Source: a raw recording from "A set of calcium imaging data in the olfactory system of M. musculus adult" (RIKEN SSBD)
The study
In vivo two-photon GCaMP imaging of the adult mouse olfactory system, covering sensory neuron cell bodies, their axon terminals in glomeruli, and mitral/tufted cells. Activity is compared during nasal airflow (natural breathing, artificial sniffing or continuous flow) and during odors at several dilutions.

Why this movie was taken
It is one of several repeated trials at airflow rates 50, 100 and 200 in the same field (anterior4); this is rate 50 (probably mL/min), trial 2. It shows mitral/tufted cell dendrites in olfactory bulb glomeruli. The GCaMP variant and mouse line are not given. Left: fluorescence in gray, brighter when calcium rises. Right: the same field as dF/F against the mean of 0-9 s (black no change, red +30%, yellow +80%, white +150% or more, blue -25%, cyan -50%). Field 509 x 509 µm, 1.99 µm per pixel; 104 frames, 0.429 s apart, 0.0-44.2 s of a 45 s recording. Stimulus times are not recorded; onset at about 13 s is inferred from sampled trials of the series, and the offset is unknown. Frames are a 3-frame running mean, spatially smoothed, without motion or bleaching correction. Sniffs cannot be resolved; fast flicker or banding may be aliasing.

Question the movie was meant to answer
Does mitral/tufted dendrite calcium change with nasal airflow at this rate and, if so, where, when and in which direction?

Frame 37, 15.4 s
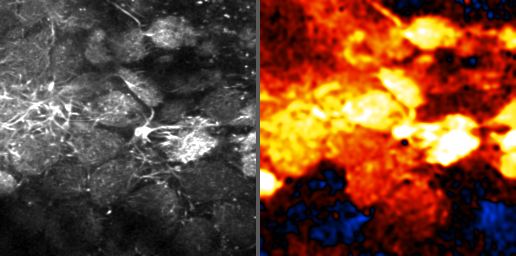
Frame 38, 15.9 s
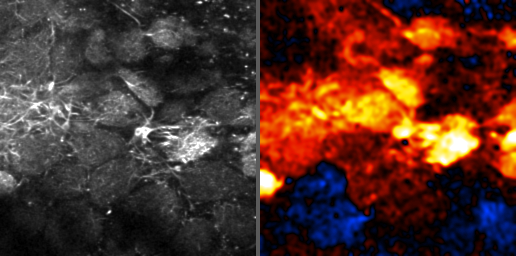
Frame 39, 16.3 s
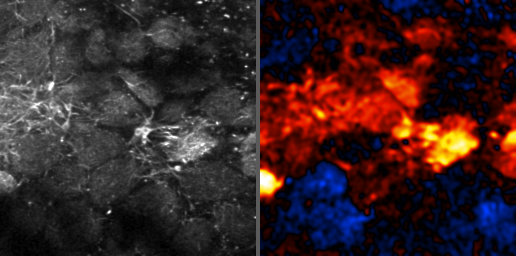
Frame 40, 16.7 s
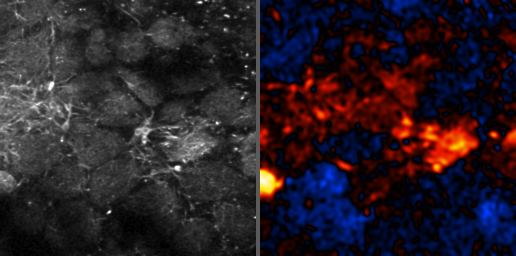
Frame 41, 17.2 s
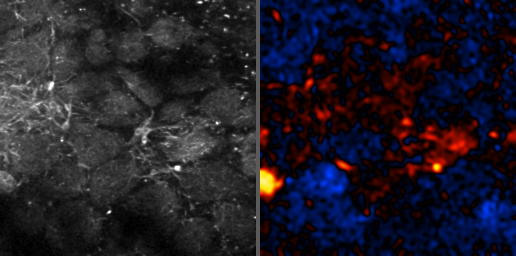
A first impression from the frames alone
One border cell ramps up as its neighbouring tufts fall silent, holds a plateau during the probable flow period, then collapses. Seen: the soma, briefly active at about 8.6 s, climbs from 15.0 s while the adjacent tufts decay. It holds about +60-90% to 22.7 s and is near its mean by 25.3 s. A thin streak beside it is raised at about 17.6-21.5 s, suggesting a filled process rather than a drifting spot. Inference: this could be a juxtaglomerular cell released from inhibition, a cell integrating flow, or an inhibitory cell helping to keep the tufts low. A tonic flow signal in one cell beside phasic tufts is not explained by the background.

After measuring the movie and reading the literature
One border cell answers airflow seconds late
When air is blown through the nose, most of this patch of the olfactory bulb lights up at once and fades within about three seconds, but one small cell at a glomerulus edge peaked about three seconds after its neighbours in all six trials viewed, and in only one of the six did it stay bright for more than eight seconds.

What cannot be tested comes first: there is no stimulus trace, no-flow movie, cell label or manipulation. Cause and cell type are open, and everything below concerns one cell in one field.

Most glomeruli here answer airflow with a burst. The tuft above our cell is half-risen by 13.7 s and, in this trial, half-fallen by 16.3 s. A small soma at the border below it is late. It climbs from about 15 s and stays bright until about 23.6 s, with a process reaching 50-60 um to the left.

The delay repeats. The soma's first peak falls at 17.2-18.4 s in 6 of 6 movies, and the median rise (69%) exceeds anything in 52 non-flow windows (at most 19%). Two of those movies are less clean: one has a bright dendrite beside the soma, one is shifted in focus. A field-wide scan also found a second late object, a process about 185 um away, so the cell is not alone.

The plateau does not repeat. Responses last 2.6-5.1 s in the other five movies and 8.6 s here. Here there are two maxima with a dip at 19.3 s, and the gray panel clips, which flattens it. The cell makes frequent transients outside flow, 18 in 205 s, so a second transient riding on the first is likely; a single long response is possible.

The mechanisms proposed are not supported. A flow integrator should last as long as the flow, but 5 of 5 other movies have the soma half-fallen by 21.0 s. A cell holding tufts down should alter their decay, but in the five rate-50/100 movies tufts decay alike whether it lasts 2.6 or 8.6 s. Release from inhibition as the burst ends remains possible: after subtraction of surrounding signal the soma rises at 16.3-17.2 s, close to tuft half-fall. The one rate-200 movie, where tufts stay raised, argues against it, but weakly.

Could processing have made this? The three-frame mean blurs times by about 0.4 s, far less than the delay. Spatial smoothing mixes in neuropil, which produces or enlarges the small early shoulder and makes raw onset look earlier; it cannot make the late peak, because the surround is falling then. Clipping affects the plateau's shape, not its existence. Registration is steady.

The nearest paper opened, PMC4219419, already describes slow, late mitral cells and glomerular-layer interneurons beside phasic tufted cells for odors. What remains new is one such cell responding to airflow, repeatably.

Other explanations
RELEASE AS THE BURST ENDS (about 20%, not excluded). For: after ring subtraction the soma rises at 16.3-17.2 s, about when tufts pass half-fall (16.3-16.7 s) in the five rate-50/100 movies. Against: in 1 of 1 rate-200 movie the tuft stays at +115% on average over 16-19 s and +77% at the soma's half-fall, yet the soma peaks at 17.6 s; but that tuft had also fallen from +220%, and the plane is shifted. The raw result that the soma is half-risen with tufts at +102 to +183% is weakened by bleed-through.
TONIC FLOW SIGNAL (about 5%). For: the fall at 23.6-24.5 s here fits the flow end inferred from 200_2 (tufts drop at 23-24 s). Against: 5 of 5 other movies have the soma half-fallen by 18.9-21.0 s, and duration shows no relation to rate (rho 0, n=6).
CELL KEEPING TUFTS LOW (about 5%). Against: tuft half-fall is 16.3-16.7 s in 5 of 5 rate-50/100 movies whether the soma lasts 2.6 or 8.6 s; duration against suppression of two glomeruli rho 0.12 and 0.41, p 0.83 and 0.42 (n=6, low power).
OFF RESPONSE (about 5%). Needs flow to stop near 15 s; sustained activity to 23 s in 200_2 speaks against it, without a stimulus trace.
DRIFT, FOCUS OR BLEED-THROUGH (under 5% for the late peak). Ring and soma time courses are opposite after 16 s in the rate-50/100 movies, and registration is steady.
COINCIDENT SPONTANEOUS ACTIVITY (under 3%). 6 of 6 at 17.2-18.4 s.

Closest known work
NEAREST: PMC4219419 (passages opened): during long odor stimuli tufted cells are phasic and adapt, while mitral cells and glomerular-layer interneurons are heterogeneous, with slow rise/slow decay or persistent increase; only about 25% of their responses peak within 3 s. Same: slow, late cells beside phasic tufts. Left as new: airflow instead of odor, and repetition in 6 of 6 trials for one border cell of unknown type.
PMC3578271 (passages opened): juxtaglomerular ON, OFF and inhibited odor responses, OFF identity tested by varying duration. Differs: odor; no delayed-ON airflow cell in the passages read.
PMC6597857 (passages opened): 9.5% of superficial tufted cells respond to clean-air inhalation; little delayed PG/short-axon response. Differs: inhalation-locked, sub-second timing.
PMC6397951 (passages opened): juxtaglomerular onsets spread over about 150 ms; some glomeruli peak long after stimulus offset. Differs: odor; much shorter onset lags.
PMC12506969 (passages opened): granule-layer GAD65 interneurons respond to airflow with strength-dependent amplitude. Differs: layer and population averages.
PMC6596515 (airflow patterns in the bulb): could not be opened.

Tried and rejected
Drift/focus as cause: not found. Plateau as a general property: rejected, 1 of 6. Links of duration to rate or glomerular suppression: none seen, but n=6. A rate-independent delay, held in my first version, is withdrawn after a check. The statement that the soma ignores tuft decay is narrowed after ring subtraction. My earlier remark that the second event exceeds spontaneous events is withdrawn: by prominence it does not (31% against up to 69%). First ROI coordinates in a check were wrong (thumbnail scale) and unused.

